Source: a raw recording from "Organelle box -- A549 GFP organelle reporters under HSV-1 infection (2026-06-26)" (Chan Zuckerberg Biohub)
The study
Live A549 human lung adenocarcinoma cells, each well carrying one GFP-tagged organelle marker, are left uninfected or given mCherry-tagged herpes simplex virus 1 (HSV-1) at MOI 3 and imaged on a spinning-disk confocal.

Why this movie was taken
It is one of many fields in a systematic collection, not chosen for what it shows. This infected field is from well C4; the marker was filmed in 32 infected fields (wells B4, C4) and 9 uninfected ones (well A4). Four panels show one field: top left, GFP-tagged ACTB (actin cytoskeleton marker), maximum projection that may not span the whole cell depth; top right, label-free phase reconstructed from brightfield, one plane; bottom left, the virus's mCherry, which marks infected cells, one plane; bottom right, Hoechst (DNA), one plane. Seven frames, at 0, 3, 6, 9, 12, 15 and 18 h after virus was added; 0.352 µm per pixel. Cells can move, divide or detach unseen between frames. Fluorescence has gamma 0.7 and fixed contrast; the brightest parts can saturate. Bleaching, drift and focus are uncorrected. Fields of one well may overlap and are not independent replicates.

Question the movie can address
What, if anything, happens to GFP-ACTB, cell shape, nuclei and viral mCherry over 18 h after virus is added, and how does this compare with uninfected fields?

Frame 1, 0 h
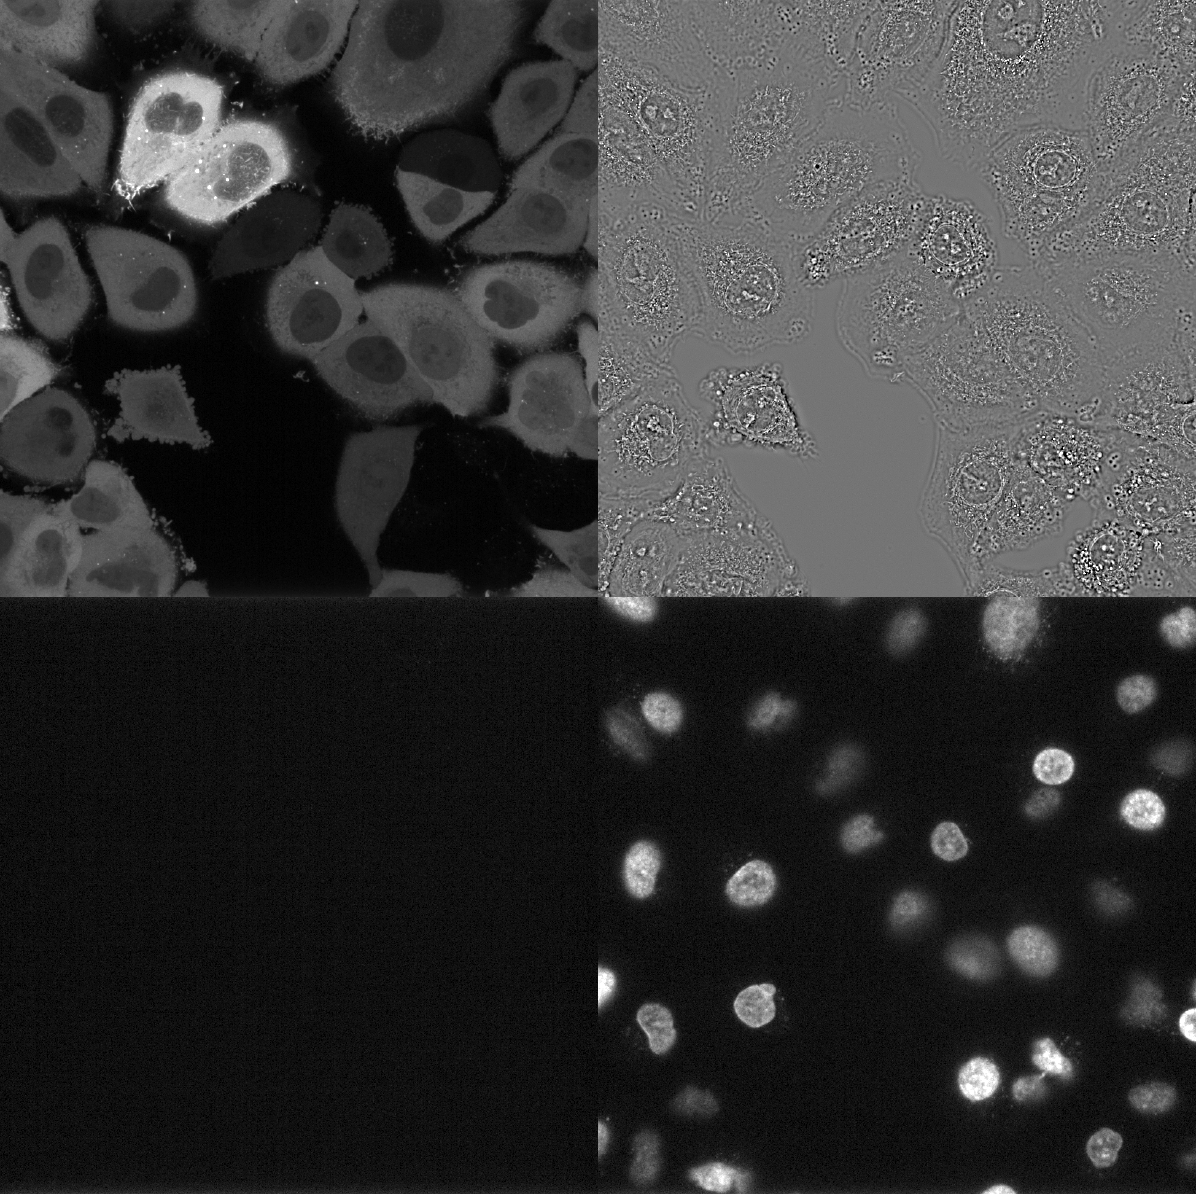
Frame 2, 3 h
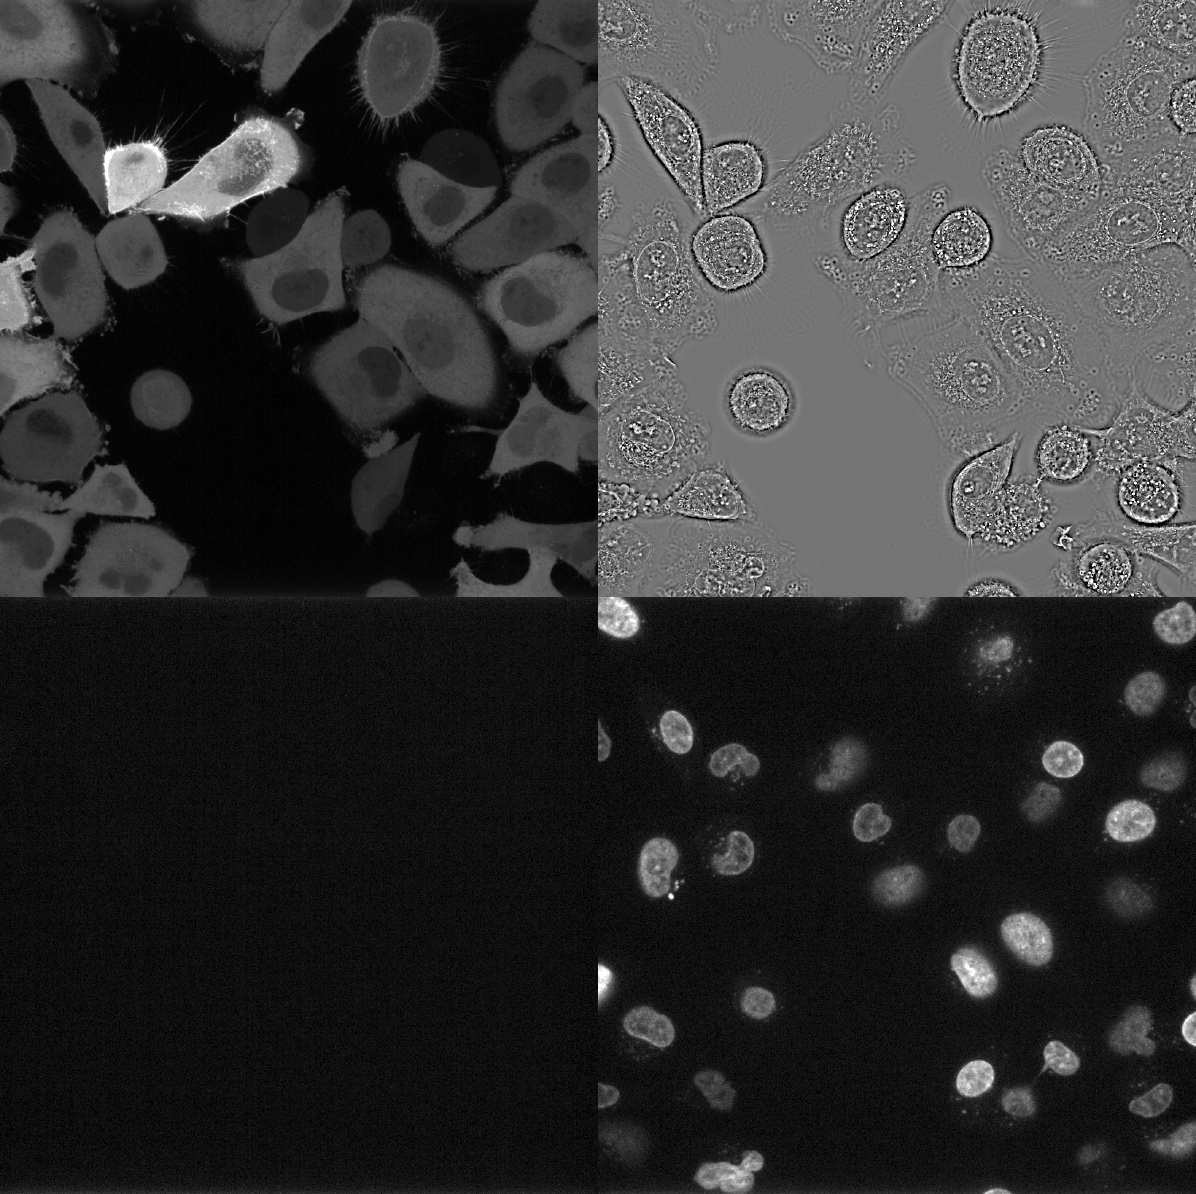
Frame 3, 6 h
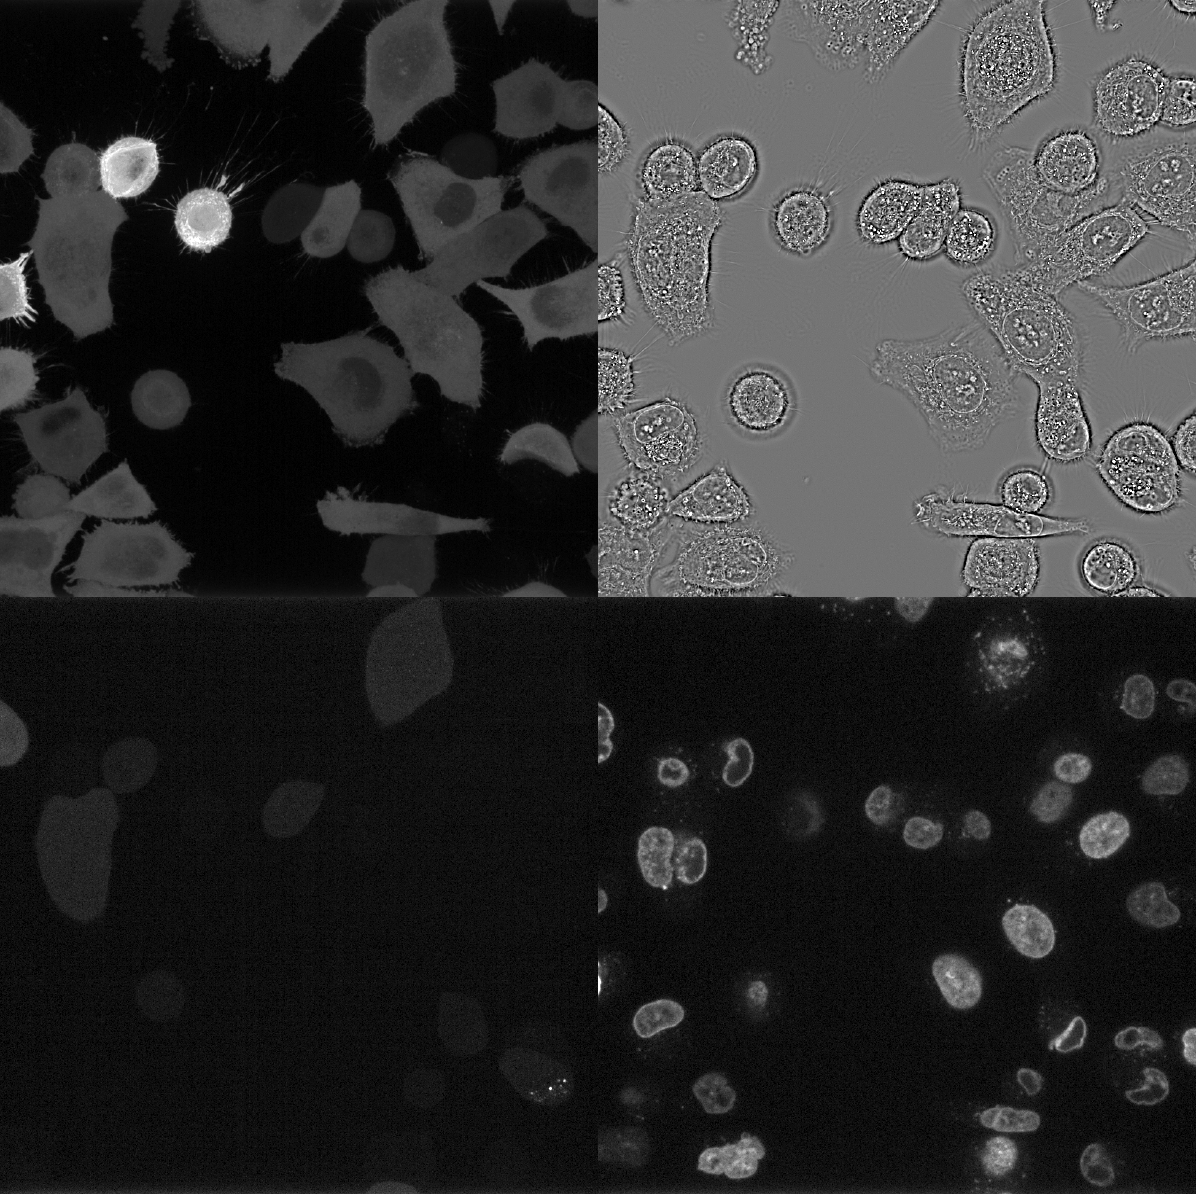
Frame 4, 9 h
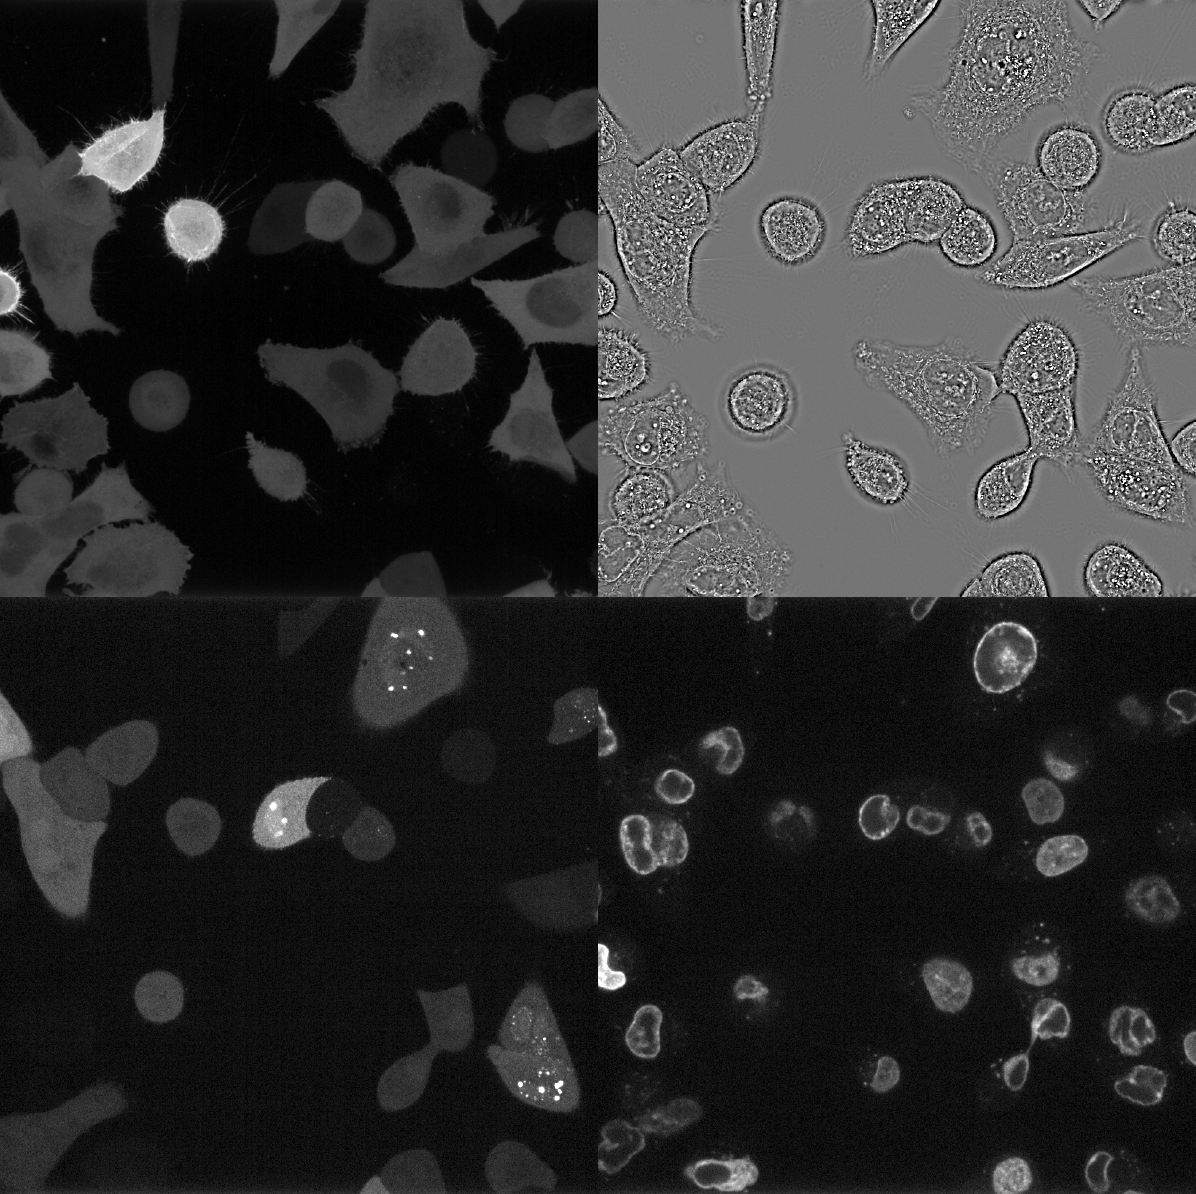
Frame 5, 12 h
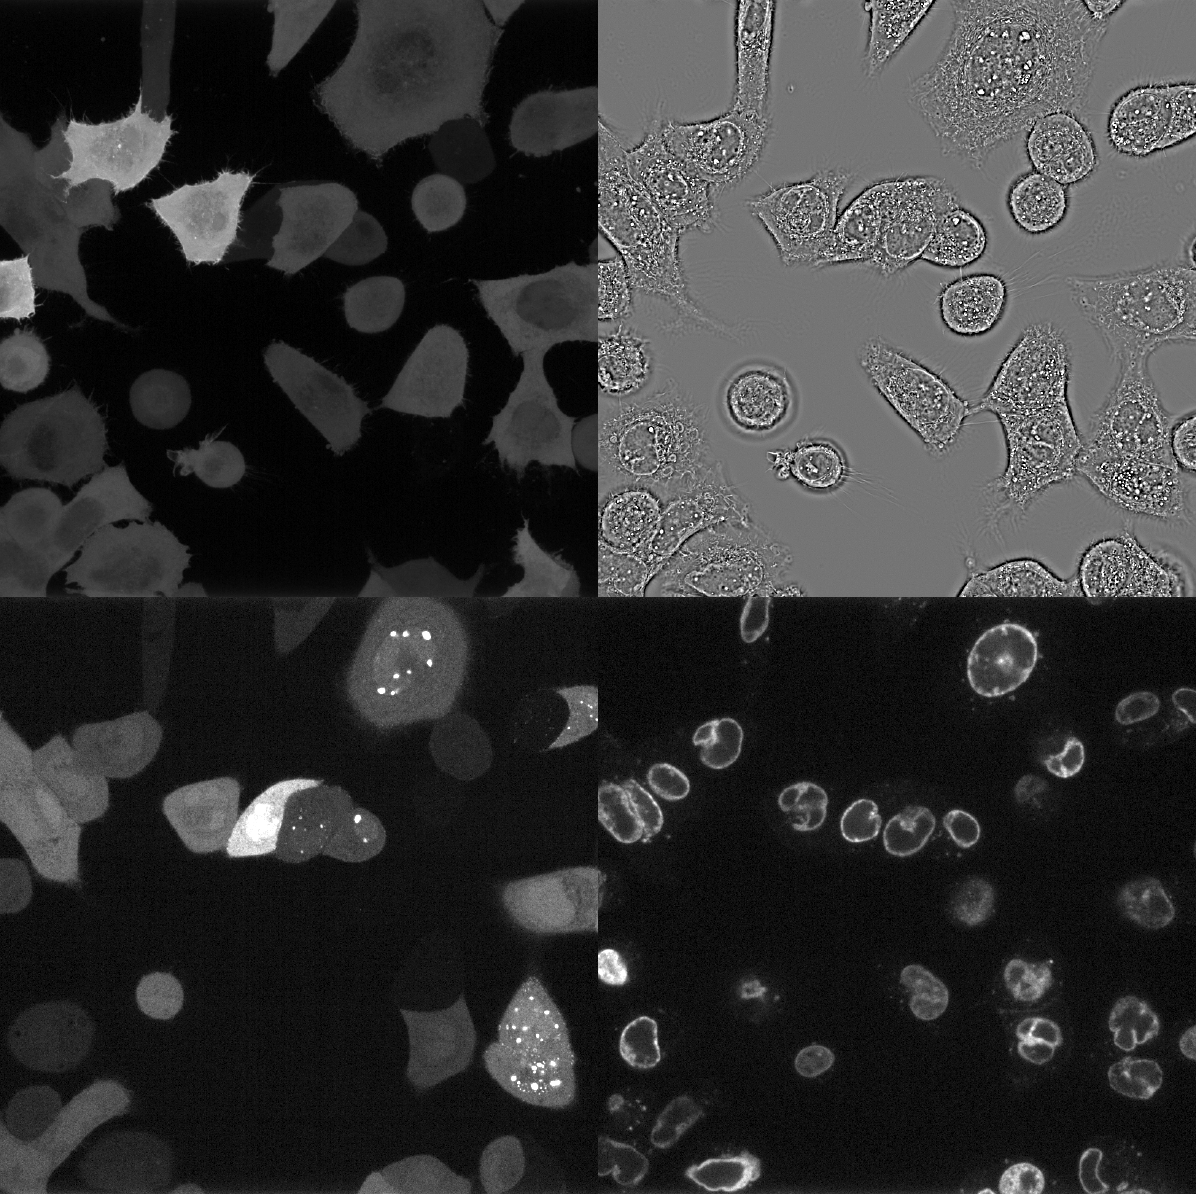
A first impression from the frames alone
Collective contraction before any detectable viral reporter. Seen: many cells pull in by 3 h, some leaving GFP-ACTB retraction fibres, while mCherry is still undetectable. The notes give cover falling from 84% to 72% at 3 h and 59% at 6 h, then holding, and report gains in three uninfected fields. Rounded cells mostly keep interphase nuclei, so mitosis does not explain it. Inference: entry signalling, incoming tegument proteins or immediate-early products could loosen adhesion before the reporter appears, but inoculum additives, a medium change or the denser starting layer could do the same. The fast onset followed by a plateau suggests a pulse-like trigger rather than an effect that grows with viral load.

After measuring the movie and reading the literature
Herpes-infected cells contract before viral reporter glow appears
In three infected fields many lung cells pulled in within three hours of adding herpes virus, mostly before its red reporter could be seen, and 15 of 26 tracked early contractors glowed by six hours against 3 of 29 others, which suggests that contraction follows each cell's own infection, although no mock-treated control exists to prove it.

A549 cells in this infected field pull in before the reporter is visible. Phase cover falls from 84% at 0 h to 72% at 3 h and 59% at 6 h, then holds; GFP cover falls in step and nuclei are not lost early. Cells become discs or ovals with dark phase edges, and the large top cell leaves GFP-ACTB retraction fibres. Main-field mCherry at 3 h is at background. GFP is a maximum projection, but the single phase plane shows the same fall, so projection did not make it.

It repeats in 2 of 2 other infected fields and is absent in 3 of 3 uninfected fields, which spread. One cell in B4_13 is already mCherry-positive at 3 h, so the reporter is late rather than strictly absent.

The deciding controls, mock or virion-depleted inoculum, do not exist here, so cause is inferred. The cells do offer an internal test: a shock felt by the whole well should not pick out cells that will express virus first. In 55 tracked cells, 3 h contraction predicts mCherry at 6 and 9 h (Spearman 0.60, 0.61); 15 of 26 early contractors are positive at 6 h against 3 of 29 others. The link survives removal of edge cells (n = 34), smaller windows, stricter linking (n = 30), restriction to cells flat at 0 h (n = 24), and control for GFP, nuclear size and spacing (partial 0.48). The same test in 29 uninfected tracks is null, with 0 of 29 mCherry-positive.

Some results cut against it. Contraction comes first in 43 of 55 tracks, or 35 of 55 after removing cells never positive by 12 h or contracted at 0 h, and only 24 of 55 under a strict threshold. Five of 55 turn positive without scored contraction. The 0 h score correlates weakly (0.34), and two fields lose significance alone at 9 h once edge cells go. Nuclear rim ratio at 3 h predicts nothing. About half of starting nuclei were tracked.

I therefore favour rounding as part of each cell's own infection, at about 80%; a cell state that favours both, or a toxin carried with virions, remains open. The first reader's pulse is not supported: cells contract over 3-9 h, and cover stops falling once 81-91% are contracted.

The record has no paper. The nearest paper opened, PMC5215335, ties HSV-1 rounding to focal adhesions in mutants. What is left as new is the same-cell forecast of reporter onset from early shape, in three fields of two wells. A useful new case of a known cytopathic effect; UV-inactivated or virion-depleted inoculum with 5-10 min imaging would decide.

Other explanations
(a) Virus-independent inoculum, medium or handling effect uniform across the well: about 8%. For: onset by 3 h, no mock. Against: contraction at 3 h is selective for cells that later express mCherry earliest, and cover does not recover.
(b) Cell state that makes a cell both round easily and express virus early, or a toxic component dosed with virions: about 10%. For: correlation is not cause, 0 h score correlates weakly. Against: holds in cells flat at 0 h and after control for GFP, nuclear size and spacing. Not excluded.
(c) Density: about 1%. Two uninfected fields pass through 83-90% cover without contracting, though at later times.
(d) Mitosis: under 1%; interphase nuclei in rounded cells by eye.
(e) Artefact of focus, projection, window or tracking: about 1% for the contraction. GFP is a maximum projection, but phase is one plane and agrees. For the correlation, thickness could raise single-plane mCherry, yet partial correlations controlling contraction at the time of reading are 0.57 (9 h) and 0.54 (6 h), and 9 h contraction barely predicts 9 h mCherry (0.22). Neighbour sharing inside the window remains possible; windows of 50 and 60 px give the same result.
(f) Pulse-like trigger (first reader): not supported. Contraction is spread over 3-9 h and the plateau comes when 81-91% of cells are contracted. 3 h frames cannot exclude a pulse with variable delay.

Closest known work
Nearest: PMC5215335 (opened, passages): HSV-1 lacking pUL7 and/or pUL51 rounds cells faster than wild type, with weaker focal adhesions. Same: rounding and adhesion. Differs: mutant comparison, clearest in cells fixed at 16 h, wild-type cells kept focal adhesions, no order against a reporter.
PMC6249643 (opened, passages): live label-free HSV-1-GFP in HeLa, cytopathic effect from 8-10 h at MOI 10. Differs: no HSV-1 time point between 0 and 8 h. Its mention of early rounding then late flattening is for vaccinia.
PMC10385634 (opened, passages): ICP4-linked Rap1b, CDC42 and RAC1 activation; stress fibres, lamellipodia and filopodia, not contraction.
PMC2882321 (opened, passages): ICP0 in nuclei of many cells at 3 h and cytoplasmic after 5 h; by its title it dismantles microtubules. No rounding passage returned.
PMC6570482 (opened, passages): live ICP4-YFP, variable onset and rate between cells; shape not measured in passages read.
That HSV rounds cells is textbook knowledge. Left as new: the same-cell link between shape at 3 h and mCherry at 6-9 h.

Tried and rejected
Two scripts failed and were rerun. Watershed cell area was noisy (uninfected medians jump, e.g. 464 to 231 µm2), so it is secondary; the 3 h/0 h area ratio agrees in sign (rho -0.44 and -0.43, n = 26). Nuclear ring ratio as predictor: null. Nuclei counted above mCherry 6 include false positives at bright frame edges, so edge cells were excluded in the check. Strict contraction threshold weakens the order. Pulse trigger not supported.

